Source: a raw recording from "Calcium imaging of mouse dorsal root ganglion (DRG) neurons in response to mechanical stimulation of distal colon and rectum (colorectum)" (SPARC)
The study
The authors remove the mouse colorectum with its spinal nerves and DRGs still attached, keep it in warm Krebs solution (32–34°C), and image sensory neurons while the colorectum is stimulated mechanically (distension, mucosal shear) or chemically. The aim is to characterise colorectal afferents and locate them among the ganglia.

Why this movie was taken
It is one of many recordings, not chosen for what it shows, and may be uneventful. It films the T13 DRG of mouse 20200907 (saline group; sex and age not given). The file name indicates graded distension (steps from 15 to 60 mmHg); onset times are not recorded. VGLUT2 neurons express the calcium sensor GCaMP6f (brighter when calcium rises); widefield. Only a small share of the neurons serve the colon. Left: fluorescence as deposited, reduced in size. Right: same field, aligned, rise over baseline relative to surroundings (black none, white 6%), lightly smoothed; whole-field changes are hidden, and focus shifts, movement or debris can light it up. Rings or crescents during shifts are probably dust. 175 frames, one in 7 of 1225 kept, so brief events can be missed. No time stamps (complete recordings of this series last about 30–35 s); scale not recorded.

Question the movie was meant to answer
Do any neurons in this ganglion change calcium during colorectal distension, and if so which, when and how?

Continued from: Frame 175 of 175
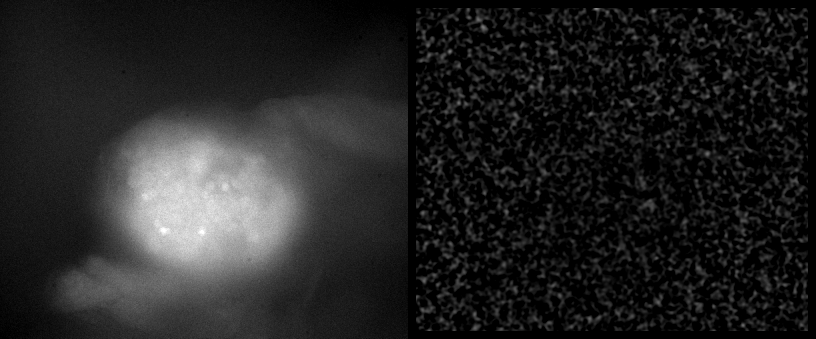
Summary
Sensory neurons of the T13 ganglion carry signals from body and viscera to the spinal cord. When spikes invade a soma, voltage-gated channels admit calcium, GCaMP6f brightens, and pumps and internal stores then restore rest. Times assume about 0.2 s per kept frame.

Pressure was not recorded, but the ganglion shifts slightly at frames 7, 31, 40, 64, 73, 97, 106 and about 131. Other distension recordings, including a second mouse, move at matching frames; a shear recording lacks this pattern. Four steps of nearly 5 s are therefore probable, matching a published protocol of 15, 30, 45 and 60 mmHg for 5 s each (PMC6513768).

A first neuron, beside a pair of bright somata, took up calcium abruptly at frame 29 (about 6 s), peaked at about 3.4% at frames 40–41, then kept a shoulder of about 1–2% with small increases near frames 57 and 77, reaching rest only at about frame 95 (19 s). A second neuron, a bright soma near the ganglion's edge, rose from frame 83, held 2–3% to about frame 101 (17–20 s) and faded slowly, still about 1% at frames 135–145. The first neuron rose again from about frame 135 (27 s), reached 3–3.5% by frame 159 and stayed raised to the end. Most visible somata showed no response.

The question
Two somata changed calcium: the first neuron (frames 29 to about 95, and 135–175) and the second (from 83, plateau to about 101, then a long tail). Both signals are compact, stay in place and stand well above the ganglion's flicker, so they are probably real calcium rises. A brief spot beside the second neuron at frames 119–128 is a weak third candidate, because the tissue jerked then. Two blurred spots at the lower margin were raised from the first frames and faded by about frames 70–85; cells recovering or slow drift could explain them. Frame 40 shows the first neuron's peak, frame 99 the second's rise.

Distension is not shown to be the cause. Against the inferred steps, the first neuron began late in the lowest step, peaked between steps, and fired longest after the last release. The second began about 2 s into the third step, outlasted it and did not rise at the fourth. Neither grew with step order. This speaks against simple stretch coding, but the step times are inferred, and one run cannot exclude late, contraction-driven or after-responses. The silence of other cells does not exclude colonic afferents, since brief, deep or sparse activity could be missed.

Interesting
1. The first neuron's longest bout came after the probable release of the last step. Rebound contraction of the colon could drive it, or spontaneous firing; in vivo imaging of another mouse ganglion classed about 8% of neurons as spontaneously active in saline controls (PMC11017743). Its timing after the last shift is fairly clear, its cause unknown. Synchronised pressure and diameter recording, and runs without distension, would separate these.

2. Both cells lost calcium far more slowly than the 1–2 s usual after spikes in this preparation (PMC6513768). Continued sparse firing or slow release from mitochondria could sustain the shoulder. I am confident of the shoulders, not of their source. Full-rate imaging, or silencing the nerve with lidocaine, would tell them apart.

3. Several somata stayed bright without rising, while one bright soma, the second neuron, did respond. Steady brightness could mean strong expression, shallow position or high resting calcium from stress. I am confident of the steady brightness, not of its cause. Ratiometric calcium imaging, a viability dye and a brief high-potassium challenge would test whether the silent bright cells are healthy and excitable.

